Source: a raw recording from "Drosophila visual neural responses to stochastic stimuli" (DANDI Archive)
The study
The authors change ion channel expression in single neuron types of the fly motion-detection circuit, and ask how the timing of excitatory and inhibitory inputs to the direction-selective T4 and T5 cells bears on speed tuning. Mi1 is one of the excitatory inputs to T4 (light edges).

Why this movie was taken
The collection records calcium responses of circuit neurons, in control and manipulated flies, to visual stimuli. Here a living female Drosophila expresses the bacterial sodium channel NaChBac in Mi1. One panel shows two-photon fluorescence (930 nm excitation) of Mi1 axons in the optic lobe with GCaMP6f, brighter when calcium rises. The clip is an excerpt of 59.69 s, 195 frames, each averaging 4 raw frames, so fast changes are blunted. Times assume the stated 13 Hz; the series header says 3 Hz, taken to be an error. What stimulus was shown, and when, is not stored. Frames appear already motion-corrected (possible black margins and jumps), with 1 px smoothing, fixed contrast, 2x enlargement and no bleaching correction. Horizontal stripes or uniform flicker are probably stray stimulus light. Scale is not recorded; orientation may be rotated or mirrored.

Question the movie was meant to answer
Does calcium fluorescence in these Mi1 axons change during the visual stimulus session and, if so, where and with what time course?

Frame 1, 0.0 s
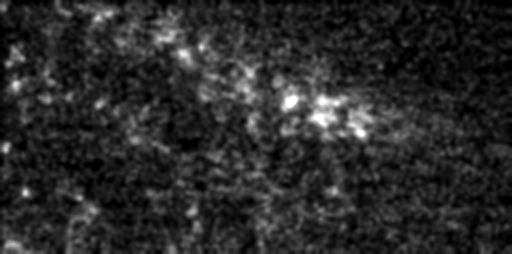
Mi1 neurons are medulla cells repeated about once per visual column, so a row of their terminals forms a map of visual space. From other work, L1 releases glutamate and hyperpolarizes when light increases, so Mi1 loses inhibition, depolarizes, admits calcium and excites T4 dendrites in layer M10 with acetylcholine. That sign change is not made at one synapse: ON responses need the glutamate-gated chloride channel GluClα and GABA receptors, yet survive loss of GluClα from single cell types postsynaptic to L1 (PMC6845231). NaChBac, a bacterial sodium channel that opens on depolarization and inactivates slowly, could amplify and prolong Mi1 responses or make the cell regenerative; it can also do the opposite, as in Kenyon cells, where it lowers excitability (PMC12487611). The recording asks whether terminal calcium changes, and whether columns change together or in sequence.

At the start, GCaMP6f fluorescence is concentrated in clumps along an oblique band, probably a terminal layer cut across several columns. The clumps suggest separate arbors, though one cannot be assigned to one cell. A few neighbouring arbors partway toward the band's tapering tip far outshine the rest, while dimmer arbors continue on both sides and scattered puncta lie outside it, perhaps neurites or other layers. These bright arbors may hold more calcium, but more indicator or better focus would look the same. One frame gives no baseline, so whether they are responding or resting is still open.

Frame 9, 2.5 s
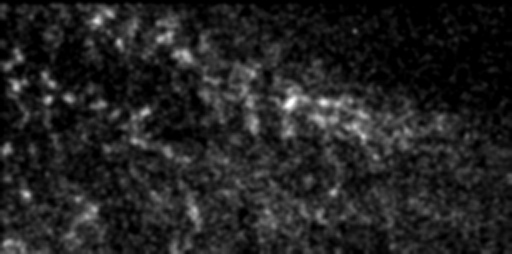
Mi1 columns change unequally over the first seconds, as local calcium changes would make them. The paired arbors beside the brightest terminal and the forked arbor beyond them lose about a quarter of their fluorescence within 0.6 to 0.9 s. The brightest terminal holds until 1.2 s and then dips, while the arbors toward the tip gain about half by 1.5 s before slipping back. GCaMP6f clears over hundreds of milliseconds, so pumps and exchangers removing calcium after Mi1 repolarizes fit the pace of the losses, and calcium channels opening in other columns would fit the gain.

The background outside the tissue swings at the same time, low at 1.5 and 2.5 s and high at 2.2 s, probably because the stimulus light is fluctuating. Stray light therefore supplies part of the brief brightening at 2.2 s, though the terminals still gain a little more than the background does. Fine outlines of the arbors vary from frame to frame, but few photons are collected per frame, so this alone does not show the brain moving.

The first frame was probably not a resting baseline. No ordered spread across columns is evident, and nothing yet shows an effect of NaChBac.

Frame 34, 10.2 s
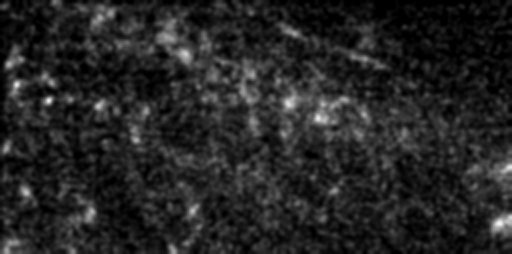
The Mi1 terminals lose a shared signal between 5.2 and 6.2 s, probably because they repolarize and calcium stops entering. The brightest terminal, its paired neighbours, the forked arbor and the tip all fall by about a third in under a second and mostly stay low afterward, apart from a brief brightening centred on 7.4 s. Until then they had stayed high, the brightest terminal peaking at 3.4 s.

The fall comes as the stray light changes character: the background swings widely up to about 5.2 s, then becomes steady with faint stripes. Its average level hardly differs, so the terminals seem to lose drive when the light stops fluctuating rather than when it dims. Lost light cannot account for the fall, because background-corrected fluorescence drops too.

A separate event begins at 8.6 to 8.9 s, when two bright patches enter beyond the band's tip, persist and strengthen to 10.2 s, and thin straight processes, probably Mi1 neurites, appear outside the band. New tissue appearing locally fits a tilt or axial shift of the brain there. The terminals keep their places and were already low for about 3 s, so this movement did not cause their fall.

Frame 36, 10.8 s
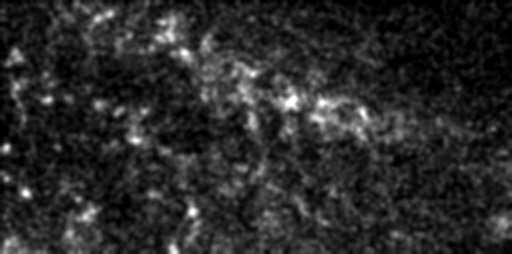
The Mi1 terminals brighten together within about 0.3 s, most simply because they depolarize and calcium channels open across several columns. Between 10.2 and 10.5 s the brightest terminal gains nearly half, the forked arbor and the tip about 40%, and arbors farther back about 20%; most hold or extend the gain at 10.8 s. The background outside the tissue stays near its low level, so stray light does not supply the rise. The stripes that marked the steady-light period weaken in the same step, so a change in the stimulus may have triggered it.

The brain is also returning to its earlier position. The thin neurites outside the band fade at 10.5 s and are gone by 10.8 s, and the patches beyond the tip dim. However, at 10.5 s the patches still keep about three quarters of their strength while the terminals have already made most of their gain, and the arbors that brighten are the ones visible before the shift. Refocusing could add to the gain but probably does not account for most of it.

The columns rise without a resolvable order at this frame rate, and NaChBac's contribution cannot be judged from a rise alone.

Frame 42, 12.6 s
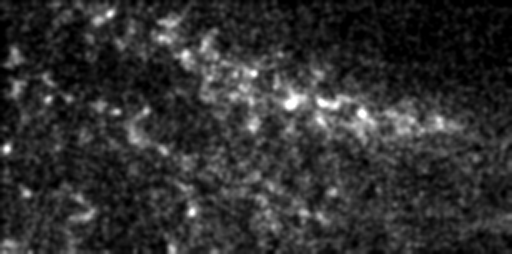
The Mi1 terminals dip and then rise sharply together, a strong candidate for shared calcium entry. They fade from 11.1 to 11.7 s, by roughly a third in most arbors, while the stray light rises to one of its highest levels so far. They partly recover at 12.0 to 12.3 s as that light falls. By 12.6 s the brightest terminal has gained a quarter, the pair, fork and arbors farther back half or so, and the tip arbors have more than doubled. The background drops in that step, so stray light cannot supply the gain.

Depolarization opening calcium channels across adjacent columns would do this, and GCaMP6f can rise within one such step. The loss during brighter stray light is unexpected for an ON cell, unless light at these columns differs from light reaching the detector or they are inhibited by their surround.

Some arbors look more compact than at 10.8 s, but outlines vary this much from photon noise, and all the main arbors gain in place. A change of imaging plane is therefore a weaker explanation. The columns rise without a resolvable order, and NaChBac's contribution cannot be judged.

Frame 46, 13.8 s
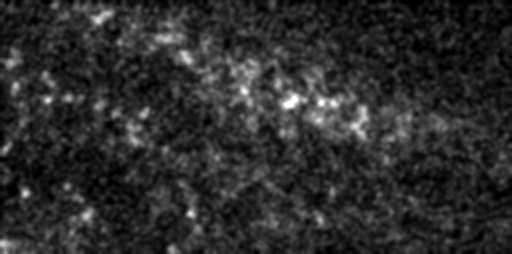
The Mi1 terminals complete a rise and fall with a plausible calcium time course. The brightest terminal, its neighbours and the arbors farther back peak at 12.9 s, while the tip has already peaked at 12.6 s. All then decline through 13.2 and 13.5 s to 13.8 s, losing between a quarter and almost half of their fluorescence. Repolarization followed by calcium extrusion would do this, and a decline lasting about a second is slow enough for residual calcium entry to contribute beyond GCaMP6f's own clearance.

The rise in background at 13.8 s, probably stray light, hides part of the continuing loss, most noticeably beside the brightest terminal. A thin process crosses the band near 13.5 s, and one neighbour looks like a bar, a spot and then two spots. With so few photons per frame such outlines are unreliable, so they do not show that the imaging plane changed.

The brightest terminal remains the brightest throughout, so it probably has more indicator, higher resting calcium or better focus than its neighbours. A prolonged NaChBac depolarization could slow the decline, but the stimulus driving it is unknown and this fly alone offers no control decay.

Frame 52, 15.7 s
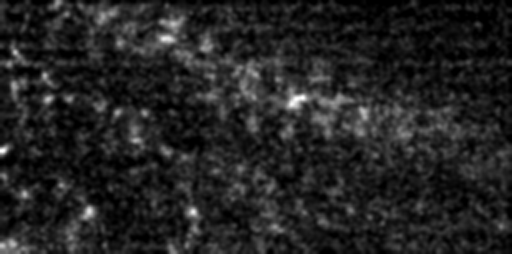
The Mi1 terminals settle gradually to a lower level, probably as calcium entry wanes, with no new shared rise. The pair and forked arbor drop by about a sixth at 14.2 s. Most terminals then drift down through 15.7 s, when the fork holds about two thirds of its 13.8 s signal. The background falls in that first step, but the terminals lose fluorescence even after stray light is allowed for.

The light regime changes alongside. From 14.2 s the background stops swinging and stays steady, and stripes, probably the regular flicker of the stimulus display, appear at 15.4 to 15.7 s. The earlier shared fall near 5.5 s also came when the stray light became steady, so Mi1 may be driven by changing light and relax when the light is constant.

A short process ending in a swelling, probably an Mi1 axon with a varicosity, crosses the band at 14.5 s and is fainter in neighbouring frames. At this signal level its shaft can drop into the noise without the brain moving. The brightest terminal again stays above its neighbours, favouring a standing difference in indicator, resting calcium or focus. NaChBac's effect remains unreadable.

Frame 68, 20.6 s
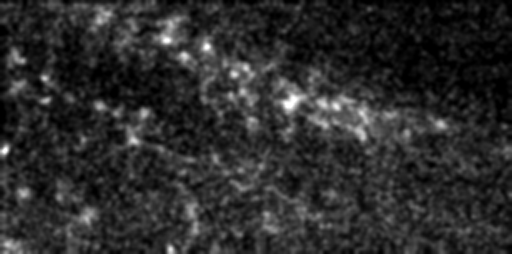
The Mi1 terminals brighten across many columns, a strong candidate for a shared calcium rise, after about 4 s of low, slowly declining signal. The rise begins at 20.3 s and is nearly complete at 20.6 s: the forked arbor doubles over these 0.6 s, the brightest terminal and its pair gain about half, the tip about 40% and arbors farther back about 30%. By 19.7 s even the brightest terminal had faded close to its neighbours' level, so a standing difference in indicator or resting calcium cannot alone explain its brightness.

Depolarization spreading through Mi1 would produce this gain. The background stays at the level it held all through the low phase, which rules out stray light. The stripes that ran through the low phase weaken at 20.0 s, just before the rise, and a similar rise at 10.5 s also came as they weakened. Both facts point to a change in the stimulus about every 10 s.

Thin neurites outside the band look sharper at 20.6 s, as they would if calcium also rose in them, although refocusing could do the same. Columns show no resolvable order, and the decay, where NaChBac might prolong calcium entry, is not yet seen.

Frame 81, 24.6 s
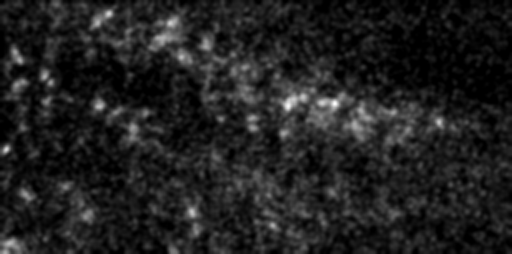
The Mi1 terminals hold the brightness gained at 20.6 s for almost 4 s, with dips and peaks, then drop. The brightest terminal peaks at 22.5 and again at 23.7 s, is still high at 24.3 s and falls by about a quarter at 24.6 s, when the tip and the arbors farther back drop too. GCaMP6f clears in hundreds of milliseconds, so one brief calcium pulse would not last this long; Mi1 must have kept admitting calcium or been driven repeatedly.

The background outside the tissue now swings between very dark and clearly raised from 21.2 to 22.8 s and stays uneven afterward, unlike the steady, striped background of the preceding low phase. Fluctuating stimulus light would repeatedly excite an ON cell such as Mi1, and because calcium rises more on excitation than it falls on inhibition, its average would stay high. Slow NaChBac inactivation could help sustain it, but is not needed to explain it.

An oblique neurite and small arbors below the band vary between frames. Their changes are within what photon noise produces, while the band keeps its overall pattern, so the plateau is probably not a focus effect.

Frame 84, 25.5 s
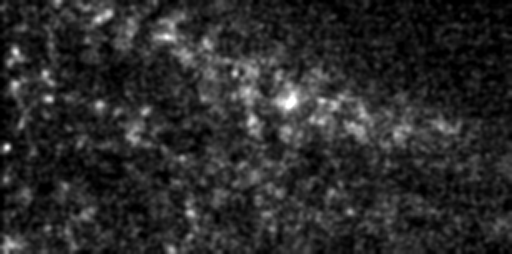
The Mi1 terminals recover from the low at 24.6 s, but only the brightest keeps gaining. The tip and the forked arbor regain part of their loss by 24.9 s and then stay level, the paired neighbours slip back, and arbors farther back recover modestly. The brightest terminal rises through 24.9 and 25.2 s and is clearly larger and brighter at 25.5 s, half again its 24.6 s level. The drop at 24.6 s was therefore a brief dip for that terminal rather than the end of its calcium signal.

The background outside the tissue is higher at 25.2 and 25.5 s than at 24.6 s, but it has only returned to the steady level seen in the earlier low phases. The fluctuating part of the stimulus is probably ending here. That makes the last gain more likely a lingering or renewed local calcium entry than a response to a brighter light.

The next arbor back changes outline between frames, and a fine process appears to link puncta outside the band; both are near the noise. One terminal staying active after its neighbours level off could reflect NaChBac-prolonged depolarization or a different local stimulus, and these cannot be told apart.

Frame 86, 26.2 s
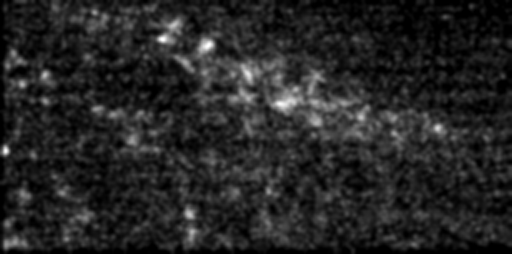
Most Mi1 columns are now losing signal while the brightest terminal fades last, as if calcium entry stops earlier in some columns than in others. The forked arbor and the tip drop by 15 to 20% between 25.5 and 25.8 s, while the brightest terminal and the arbors just behind it still gain slightly before falling by 26.2 s. Repolarization ending calcium influx, with extrusion following, would do this. The stray light is steady and stripes are returning, so the fluctuating stimulus has probably stopped, as it had at the two earlier losses.

A terminal still farther back becomes a compact bright spot at 26.2 s. Calcium entering there while it clears elsewhere is possible, but only this arbor suggests it and the columns between show no ordered spread.

An empty lower margin appears from 25.8 s, and the image shifts by a small fraction of an arbor spacing in that frame. Slight movement could therefore contribute to changes in single arbors, though not to the loss across the band. Whether NaChBac holds the brightest terminal depolarized longer than its neighbours cannot be decided here.

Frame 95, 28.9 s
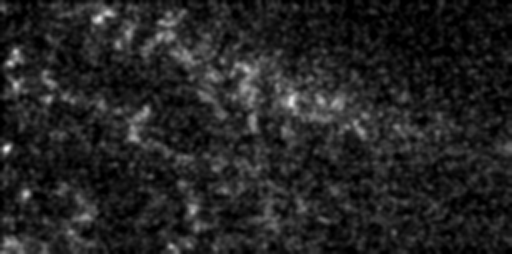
The Mi1 terminals dim gradually over about 2.5 s with no shared rise, probably as they return toward rest. The brightest terminal and the forked arbor lose over a quarter of their signal between 26.2 and 28.9 s and the tip over a third, while the paired neighbours change little because they had already fallen. Calcium extrusion after repolarization would give such a loss, although GCaMP6f alone would finish sooner, so calcium entry probably declines slowly too.

The stray light is steady and striped throughout, as in the earlier low phases, which again links weak Mi1 signal to unchanging stimulus light. The arbor farther back that had become a compact bright spot is diffuse and weaker at 26.5 s, when the empty lower margin vanishes, so a small sideways return of the brain probably contributed to that one change.

Puncta away from the band persist, and a branched neurite below it is clear, broken and clear again at this low signal. The dimming is therefore concentrated in the band rather than spread over the field, as a change in Mi1 terminal calcium would be. The slow course could include NaChBac current, but a waning synaptic drive would look the same.

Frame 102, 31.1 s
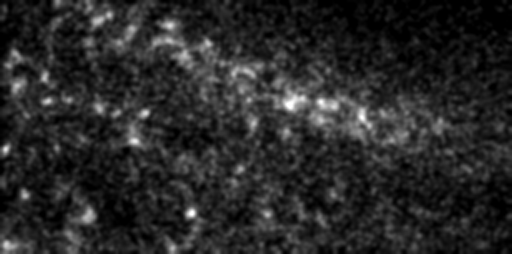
The Mi1 terminals brighten across adjacent columns between 30.2 and 30.5 s, a strong candidate for shared calcium entry that ends the low phase. In that step the brightest terminal gains about 30%, its paired neighbours, the forked arbor and the tip over half, and arbors farther back a quarter. They slip partly back at 30.8 s and are stronger still at 31.1 s. The background falls rather than rises at 30.5 and 31.1 s, so stray light cannot supply the gain.

Renewed depolarization opening calcium channels would do this. The stripes that accompanied the low phase fade as the terminals brighten, and the background starts to vary again. Similar rises began near 10.5 and 20.3 s, each as the light left its steady state, so Mi1 is probably responding to a stimulus repeated about every 10 s.

The arbor toward the tip looks streaked, faint, branched and compact in successive frames, and the neurite below the band loses its shaft. Such detail is unreliable at this photon count, while the gain itself appears in arbors already visible. NaChBac's influence cannot be judged before a decay is seen.

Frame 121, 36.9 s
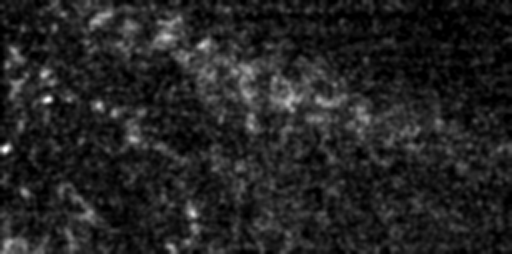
The Mi1 terminals stay active for about 4 s and then lose their signal together. They dip at 31.7 to 32.0 s, recover, and remain high to 35.1 s, with the brightest terminal, its pair and the slanted arbor toward the tip keeping largely the same positions. A single calcium pulse would not last this long, so Mi1 is admitting calcium throughout or is excited repeatedly.

The background supports repeated excitation: it swings more than twofold between 31 and 35 s, as fluctuating stimulus light would make it. From 35.4 s it is steady, with stripes from 35.7 s. The terminals begin to fall in the same second, losing a quarter or more by 35.7 s and about 40% by 36.9 s, except for arbors farther back, which hardly change. Repolarization and calcium extrusion would produce this shared loss once the changing light ends.

At 36.9 s the brightest terminal is only a faint loop while puncta away from the band persist, so the loss belongs to the active terminals rather than to the whole field. A plateau that follows the light this closely does not require NaChBac, though the channel could shape its height or its one- to two-second fall.

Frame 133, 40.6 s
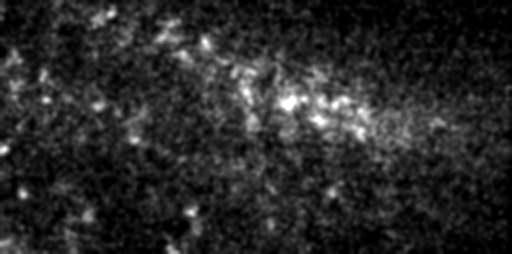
The Mi1 terminals show the sharpest shared rise so far. They stay low from 37.5 to 40.0 s, apart from a brief brightening of the strongest terminal at 38.8 s, then gain at 40.3 s and jump again by 40.6 s. In 0.6 s the brightest terminal, its pair and the tip roughly double, the forked arbor more than doubles and arbors farther back nearly double. Puncta away from the band mostly keep their positions, so refocusing is a weak explanation, and the dark background excludes stray light.

Shared rises near 10.5, 20.3, 30.5 and 40.3 s are about 10 s apart. Other flies in this collection, including a control without NaChBac, also brighten about every 10 s, so the rhythm most likely comes from a repeating stimulus that depolarizes Mi1, not from body movement or from NaChBac.

Stripes run through the low phase, when the background is steady, and weaken as the terminals brighten. They probably mark an unchanging display rather than a dark or bright one, because the average stray light is nearly the same in both phases. An ON cell would then stay quiet until the light begins to change. NaChBac could alter the size or duration of the response, but that needs matched controls.

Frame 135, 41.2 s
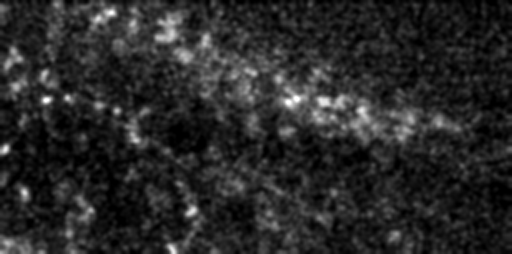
The Mi1 terminals lose about a third of their signal together within 0.6 s of the peak. The brightest terminal, its pair, the forked arbor and the arbors farther back fall by 33 to 39% and the tip by nearly 30%, about half of the loss being present by 40.9 s. The tip arbors look clearer at 41.2 s only because the background outside the tissue has risen and the middle of the band no longer dominates. Calcium extrusion can act this fast on GCaMP6f, and stray light cannot cause a loss.

A strong first response that then relaxes is what an ON cell with adaptation would give at the start of a fluctuating stimulus. The swing in stray light at 41.2 s fits such a stimulus having begun.

The brightest terminal looks like two spots, a curved process comes and goes in one frame, and a beaded neurite, probably an Mi1 axon with varicosities, emerges as a chain. At this photon count these details do not show movement, and a shared fall in all columns is better explained by calcium. NaChBac evidently does not lock the terminals at their peak, but whether it slows this decay cannot be told without a control.

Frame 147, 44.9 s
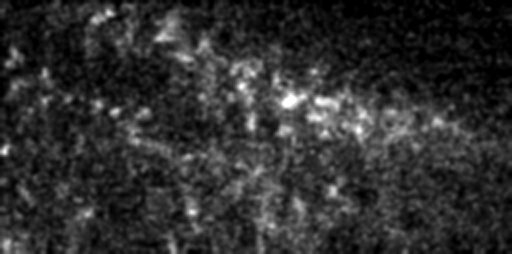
The Mi1 terminals stay active but fluctuate, so the fall at 41.2 s was not the end of this bright period. The brightest terminal regains some strength at 42.5 s, when the fork and tip do not; most columns dip at 42.8 to 43.1 s and rise together at 43.4 s. They are high again from 44.0 to 44.9 s, with brief dips of the brightest terminal at 43.7 and 44.6 s. Repeated depolarization letting calcium back in would give this uneven plateau.

The background swings nearly threefold over the same seconds, as changing stimulus light would make it. Some dips follow raised background: the terminals fall as it peaks at 42.5 to 42.8 s and brighten at 43.4 s after it has dropped. An ON cell should gain after light increments, so the local light at these columns may differ from the stray light, or surround inhibition may act.

A spot below the band often brightens with the terminals. A shared calcium rise would light both, and because the band's pattern stays the same, revisiting one imaging plane is not needed to explain it. The gain at 44.9 s occurs on a dark background. Whether NaChBac helps sustain this period remains untested.

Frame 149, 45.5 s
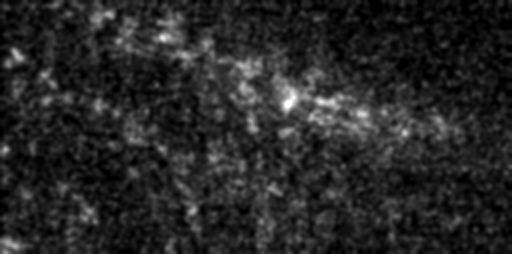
The Mi1 terminals begin to lose their signal together over about 0.6 s, probably as the bright phase ends, with the columns toward the tip leading. The forked arbor falls by about a fifth and the tip by almost a third at 45.2 s, the paired arbors by about a fifth at 45.5 s, and the brightest terminal by only about a seventh. Arbors farther back hold at 45.2 s, then drop by about a fifth at 45.5 s. Repolarization and calcium extrusion could lower fluorescence this fast, and the slightly raised background cannot account for a loss.

The background has returned from its dark excursion at 44.6 to 44.9 s to the level it held in earlier steady phases. The changing stimulus has probably stopped, as at the previous losses.

The spot below the band and the diffuse neuropil signal around it fade at the same time, which fits calcium falling in neighbouring Mi1 processes. The brightest terminal changes from a compact clump to a tapered shape but stays strong. Its slower fall could reflect a longer depolarization, more calcium to clear or different local light; only the first would point to NaChBac.

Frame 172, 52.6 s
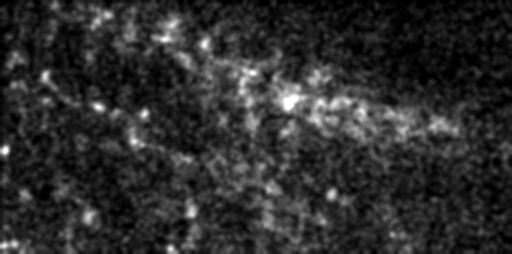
The Mi1 terminals pass through another trough and then rise together, continuing the roughly 10 s rhythm. The columns lose signal out of step: by 46.8 s the fork and tip have faded to near their resting level, whereas the brightest terminal is still close to its active level and becomes weak only at 47.7 to 48.0 s. It likewise outlasted the fork and tip near 25.8 s, so calcium entry may end later there, or calcium clear more slowly.

The signal stays low and uneven to 50.2 s. Several columns then rise sharply at 51.1 s, dip at 51.4 s while the stray light peaks, and are strong at 52.6 s. Rises near 20.3, 30.5, 40.3 and now 50.8 to 51.1 s keep a nearly constant interval. Repeated depolarization and calcium entry would give this course.

The background again behaves differently in the two phases: mostly steady with stripes during the trough, swinging widely from 50.8 s as the terminals brighten. Fluctuating stimulus light therefore remains the best explanation for the drive. The beaded neurite and the spot below the band also brighten at 52.6 s, as a calcium rise in Mi1 processes would make them. NaChBac's effect cannot be separated without a control.

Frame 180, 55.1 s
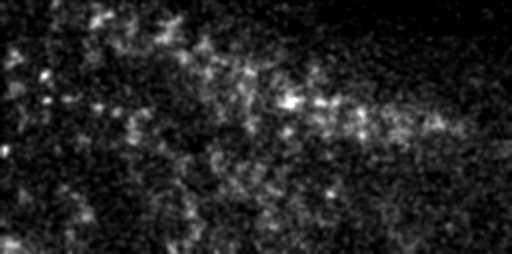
The Mi1 terminals largely hold the brightness reached at 52.6 s for another 2.5 s, so this bright phase, like those from 20.6, 31.1 and 40.6 s, is a plateau rather than a brief calcium pulse. The brightest terminal and its neighbours dip together at 53.5 s, recover by 53.8 to 54.5 s and are only modestly weaker at 55.1 s. The tip also stays high at 55.1 s. Because GCaMP6f clears within hundreds of milliseconds, such a plateau needs continued or repeated calcium entry, from a changing stimulus, NaChBac current or both.

The background remains uneven, dark at 53.2 and 55.1 s and higher between, and the stripes of the low phases stay weak. The changing stimulus has thus probably not ended, so the plateau itself does not show that NaChBac prolongs the response.

The brightest terminal looks alternately round and slanted, and the beaded neurite loses its connecting shaft but keeps most varicosities. The spot below the band weakens and returns. These details vary as photon noise would make them vary, while the band's arbors keep their places. No order across columns is visible, and without the end of the plateau, any slowing of calcium decay by NaChBac remains untested.

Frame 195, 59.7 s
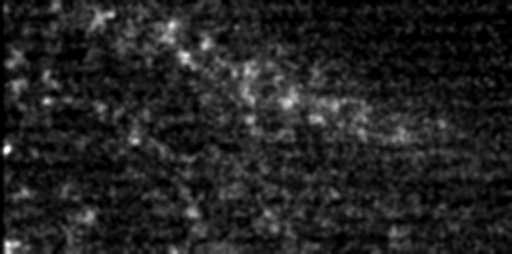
The Mi1 terminals leave their plateau out of step, the columns toward the tip first. The tip loses over a third of its signal and the forked arbor about a quarter between 55.1 and 55.7 s. Over the same time the brightest terminal and the arbor just behind it gain. That arbor stays high until 56.6 s, and the brightest terminal remains strong to about 57.5 s, flickers, and is dim by 59.7 s. The brightest terminal also outlasted the fork and tip after the bright phases ending near 25 and 45 s, so the difference between columns is partly repeatable, though not seen after every phase.

The fall of the tip is about as fast as GCaMP6f clearance allows. The slower columns must still be admitting calcium, clearing it slowly or seeing different light. Prolonged NaChBac current could do this, but the channel is expressed across Mi1 and would have to differ between columns.

From about 55.7 s the background is mostly steady and stripes return, as at each earlier loss; it is not brighter than during the plateau on average. The terminals therefore repeatedly rise while stimulus light fluctuates and relax when it is steady. A narrow empty margin at 59.7 s shows slight movement, too small to cause the decline.

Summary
Mi1 neurons carry light-increase signals through the medulla, about one per visual column, and excite T4. From other work, L1's glutamate inhibits Mi1 and light relieves this, with GABA receptors also contributing (PMC6845231), so Mi1 depolarizes and admits calcium. NaChBac could amplify or prolong that depolarization, or trigger compensation (PMC12487611).

Here the terminals form an oblique band of arbors of unequal brightness. They are bright in six periods: from the start to about 5 s, then from about 10.5, 20.3, 30.5, 40.3 and 50.8 s. Most bright periods last about 4 to 5 s and average about 40% above the dim periods between them, after background is subtracted. The rhythm has a period of about 10 s. In each bright period the stray light outside the tissue fluctuates widely; in each dim period it is steady and striped, with nearly the same average level. Such plateaus need continued or repeated calcium entry, because GCaMP6f clears within hundreds of milliseconds. The arbor pattern averaged over each period stays almost unchanged, so calcium, not movement, explains most of the rhythm. One clear shift brings extra processes into view at 8.6 to 10.8 s.

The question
Yes: terminal calcium fluorescence changes, almost certainly with the visual stimulus, although no stimulus record confirms this. The change is strongest from the brightest terminal to the band's tip, weaker in arbors farther back, and small in scattered puncta. It rises across columns within about 0.3 to 0.6 s, holds with dips for several seconds, and falls over one to three seconds after the light becomes steady.

The rhythm is not caused by NaChBac: a control fly and flies with other manipulations also cycle about every 10 s, and the control recorded over the same part of the session has stray light fluctuating at the same times. Whether NaChBac changes the size or decay of the response cannot be judged from this fly. Frame-to-frame changes in arbor outline are mostly photon noise, so they neither show movement nor reveal fine sequence.

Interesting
1. Terminals are bright while stray light fluctuates and dim while it is steady, although the average light hardly differs. Mi1 may convert light increments into calcium more strongly than decrements, so fluctuation raises its average; lost adaptation or NaChBac-supported plateaus could add to this. Confidence is high in the association, moderate in its cause. Replay the logged stimulus at several contrasts, with and without NaChBac.

2. Within bright periods, rises in stray light tend to be followed about 0.3 s later by a small fall in the terminals (for example 11.4 to 11.7 and 51.4 s), whereas four other flies, two with NaChBac, brighten with or just after such rises. Local light may oppose the average here, surround inhibition may dominate, or an imaging effect may be shared, since scattered puncta dip slightly too. Confidence is low. Map receptive fields with local ON and OFF flashes, and block the stray light.

3. The brightest terminal outlasts columns toward the tip after the bright periods ending near 25, 45 and 55 s, and arbors just behind it are slow on average too. Columns may differ in NaChBac level, calcium clearance or local light. Confidence is moderate that they differ, low in why. Compare decay after identical full-field steps with tagged NaChBac and a red reference in each column.

